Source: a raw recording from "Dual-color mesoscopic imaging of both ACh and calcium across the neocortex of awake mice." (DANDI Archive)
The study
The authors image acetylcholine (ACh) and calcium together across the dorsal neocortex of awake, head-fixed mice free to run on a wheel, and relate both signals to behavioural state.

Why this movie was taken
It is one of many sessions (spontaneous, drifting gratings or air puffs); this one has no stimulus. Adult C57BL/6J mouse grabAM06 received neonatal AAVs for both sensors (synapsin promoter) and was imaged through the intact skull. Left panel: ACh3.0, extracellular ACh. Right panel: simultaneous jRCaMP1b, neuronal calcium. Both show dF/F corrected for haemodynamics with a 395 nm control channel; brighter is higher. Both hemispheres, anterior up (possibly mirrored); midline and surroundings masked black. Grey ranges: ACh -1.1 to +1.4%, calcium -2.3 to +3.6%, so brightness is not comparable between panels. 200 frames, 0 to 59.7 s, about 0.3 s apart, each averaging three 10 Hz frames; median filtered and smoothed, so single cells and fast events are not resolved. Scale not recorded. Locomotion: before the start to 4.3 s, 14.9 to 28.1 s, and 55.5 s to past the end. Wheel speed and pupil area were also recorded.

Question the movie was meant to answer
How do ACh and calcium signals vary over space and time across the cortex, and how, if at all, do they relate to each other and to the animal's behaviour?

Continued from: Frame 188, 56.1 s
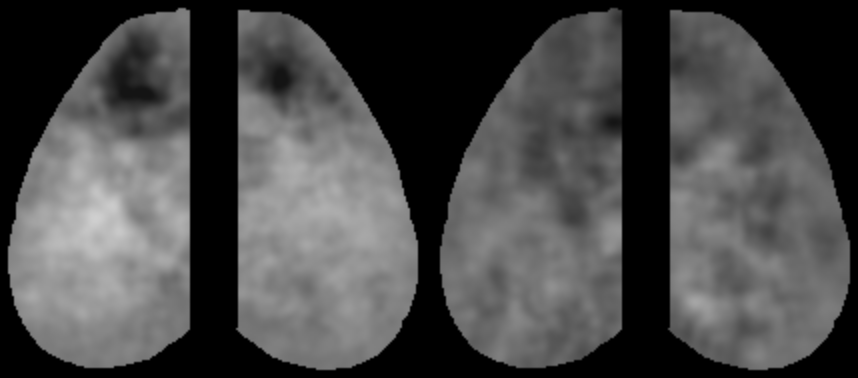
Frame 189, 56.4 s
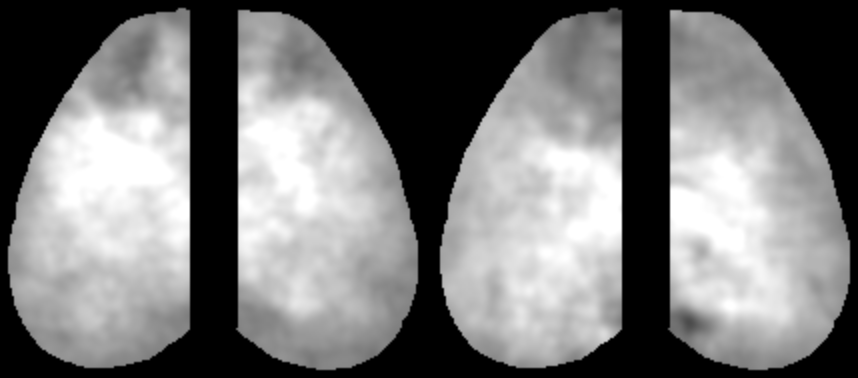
Cholinergic tone and neuronal activity surge together on both sides, 0.9 s into the run, in the broadest joint rise so far. ACh, already mildly raised at 56.1 s, reaches the display ceiling across somatomotor and medial parietal cortex and weakens toward visual cortex. Calcium jumps from near baseline within 0.3 s, strongest in medial parietal and probably retrosplenial cortex and extending into visual areas, with frontal neurons rising least. The posterior recruitment absent at 0.6 s was therefore only delayed.

Arousal accompanying running probably drives both basal forebrain and cortical neurons. A mild ACh rise came first and could have primed the cortex, but similar mild rises at rest mostly brought no surge, so it is not sufficient alone.

Frontal ACh takes part fully: it jumps by about 1% dF/F in this step, nearly as much as somatomotor and medial parietal ACh, but starts from a deep dip and so ends only about 0.4% above baseline. Release is therefore widespread, and the frontal map looks weaker because of where it began. Thin curved dark marks within the calcium rise suggest vessel or movement signal contributes at onset.

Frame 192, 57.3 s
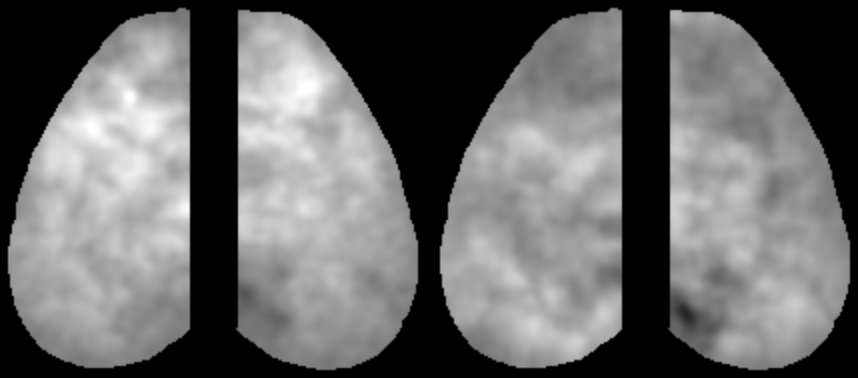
Neurons leave the joint surge while running continues, whereas ACh stays raised and its balance shifts toward frontal cortex. Medial parietal and probably retrosplenial calcium is still near its peak at 56.7 s, weakens by 57.0 s and is under half of its peak by 57.3 s. This again looks like onset-related recruitment rather than activity sustained by running, although so steep a fall is fast for jRCaMP1b and may include movement or vascular signal.

ACh eases at 56.7 s, then rises again at 57.0 s, most strongly in one hemisphere's somatomotor cortex. Frontal ACh, already above baseline since 56.4 s, roughly doubles on both sides in that same step and remains raised at 57.3 s, especially in the other hemisphere, while frontal neurons rise only modestly. A second burst that recruits frontally projecting basal forebrain neurons more strongly is plausible. Frontal ACh has gone from deep dip to strong rise in under a second, too fast for slow blood-volume change to be the sole cause of the frontal deficit. A dark posteromedial calcium spot in one hemisphere, present since 56.4 s, is probably vascular.

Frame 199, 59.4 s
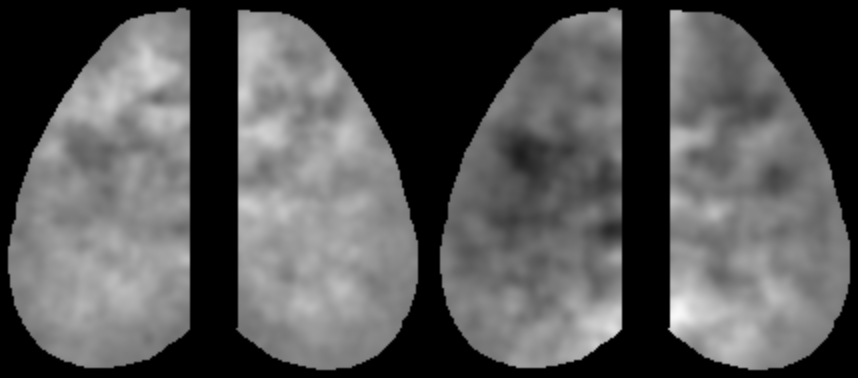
While the mouse keeps running, cholinergic tone contracts into frontal cortex and eases, and as it eases a broad burst of neuronal activity begins. Frontal ACh is high on both sides from 57.6 to 58.2 s, while somatomotor and posterior ACh falls back toward baseline. This again suggests that frontally projecting basal forebrain neurons can stay active longer than others.

Calcium is patchy until 58.2 s, then rises at 58.5 s across anterior and posteromedial cortex and peaks at 58.8 s across most of the cortex, including frontal areas, strongest in somatomotor and posteromedial cortex. Frontal ACh has fallen to about 0.3% as the burst starts but remains above baseline, and ACh rises again modestly in frontal, anterolateral and somatomotor cortex at the calcium peak. The burst thus starts while ACh is falling but not in its absence, and a shared movement or arousal signal could lift both. By 59.4 s one hemisphere's somatomotor cortex is below baseline, while posteromedial neurons, probably retrosplenial or medial visual, remain active on both sides. ACh is still moderately raised frontally and mildly elsewhere.

The steep calcium fall by 59.1 s and a medial parietal dip shared by both signals at 58.2 s suggest a movement or vascular contribution. The dark posteromedial spot seen earlier in this run is gone by 58.8 s.

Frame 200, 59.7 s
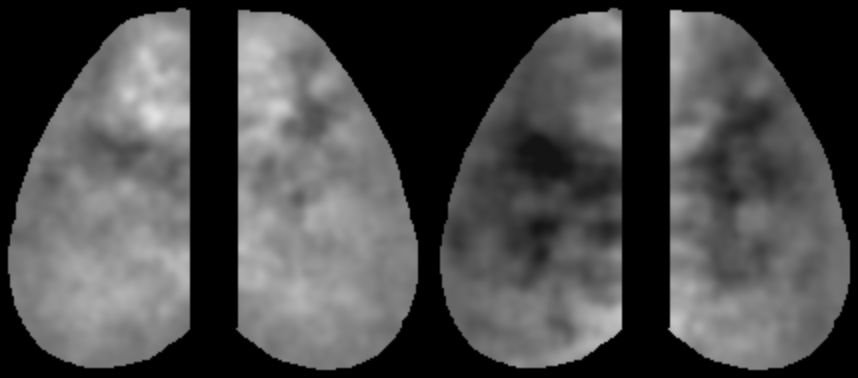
While the mouse keeps running, somatomotor and parietal neurons fall quieter as frontal cholinergic tone stays raised. The calcium dip in one hemisphere deepens to the display floor and spreads backward, and the other hemisphere now develops a weaker, roughly matching dip. Posteromedial neurons, probably retrosplenial or medial visual, stay above baseline but are less active. This is probably a quiet phase after the 58.8 s burst.

Frontal ACh holds near 0.45% on both sides, little changed from 59.4 s, and stands out more because ACh behind it slips back. Posterior ACh stays mildly raised. Small ACh dips coincide with low calcium in both hemispheres, so blood-flow or movement signal may deepen the suppression there.

Across the minute, posterior neurons are the part of the system tied most clearly to running: their calcium is above baseline in most running frames and below it in nearly all resting ones. ACh does not follow wheel speed here, yet within any one region it tends to rise and fall with calcium at the same moment. The two maps therefore differ mainly in where each signal is strongest, and arousal plus distinct basal forebrain subsets could explain ACh better than running alone.

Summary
Cortical neurons (jRCaMP1b) and the acetylcholine around them (ACh3.0), known from other work to come mostly from basal forebrain axons, form two systems that rise and fall together locally but peak in different cortex and follow behaviour differently. In the opening run, ACh is raised anteriorly while posteromedial neurons are active (0.0 s). Around the 4.3 s stop, ACh and activity rise anteriorly as posterior neurons fall into repeated quiet waves (4.5 to 14.7 s). The 14.9 s run onset recruits posterior neurons together with a modest local ACh rise (15.3 to 15.6 s), while frontal ACh falls. Posterior activity recurs through the run, peaking again at 25.8 s, and frontal ACh jumps at the 28.1 s stop. At rest, posterior neurons switch on with frontal ACh (31.8 s); ACh then comes in brief pulses, some joined by neurons (38.1, 41.4, 48.3, 54.0 s) and some not (36.0, 46.5, 50.4, 52.8 s). Frontal ACh sinks until the last run, when both signals surge broadly (56.4 s). Neurons leave first, ACh shifts frontally, a second calcium burst follows (58.5 to 58.8 s), and somatomotor neurons quieten with frontal ACh still raised (59.7 s).

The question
The movie answers much of it. Both signals vary across cortex within a second or less. Within each region they are positively correlated without a clear lag (r about 0.5 to 0.7), but their maps can differ: ACh is often regional, especially frontal, and calcium changes most in posteromedial cortex. They occupy different areas at 0.0 and 31.8 s, and several ACh pulses at rest leave neurons suppressed. Residual blood-flow or movement signal could add to the shared part.

Behaviour relates most clearly to posterior calcium. It is above baseline in nearly all frames of the first and last runs and about three quarters of the second, but in only about a tenth of resting frames, and its 3 s means follow wheel speed (r 0.83). The same relation holds in two other sessions of this mouse and in two other mice, so it is not an accident of this minute, although similar bursts occur briefly at rest. ACh does not follow wheel speed in this clip (r near 0 frontally), although frontal ACh does in those other recordings. It jumps frontally around both stops and broadly at the last onset. From 27 to 54 s frontal ACh sinks as the pupil shrinks from 177 to about 60% of median, which fits an arousal signal, as cholinergic axons show in other work (PMC5105162). With two onsets and two slow trends, this remains suggestive.

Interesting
1. Frontal ACh separates from the rest: selectively raised at 5.7 and 57.6 to 58.2 s, selectively low around 49 to 56 s, when the pupil is smallest. Distinct basal forebrain subsets or arousal level may set it. Moderately sure of the pattern, less of the cause. Test by imaging calcium in cholinergic axons, with an ACh-insensitive mutant sensor as control for blood flow.

2. Raised ACh slightly outlasts posterior activity after 31.8, 41.4 and 56.4 s. Release may set a state whose activity ends independently, or slow ACh3.0 unbinding may prolong the signal. Moderately sure of the order. Test with faster sensors, full-rate data and brief optogenetic silencing of cholinergic axons.

3. The two run onsets differ most in frontal ACh. At the first, posterior neurons respond within 0.4 s with a small posterior ACh rise while frontal ACh falls; at the second, which starts slowly from a small pupil, they respond by 0.9 s with a large ACh rise everywhere. Prior arousal or network state may gate the response. Low confidence, from two cases. Test by sorting many onsets by preceding pupil size, wheel acceleration, facial movement and ACh level.

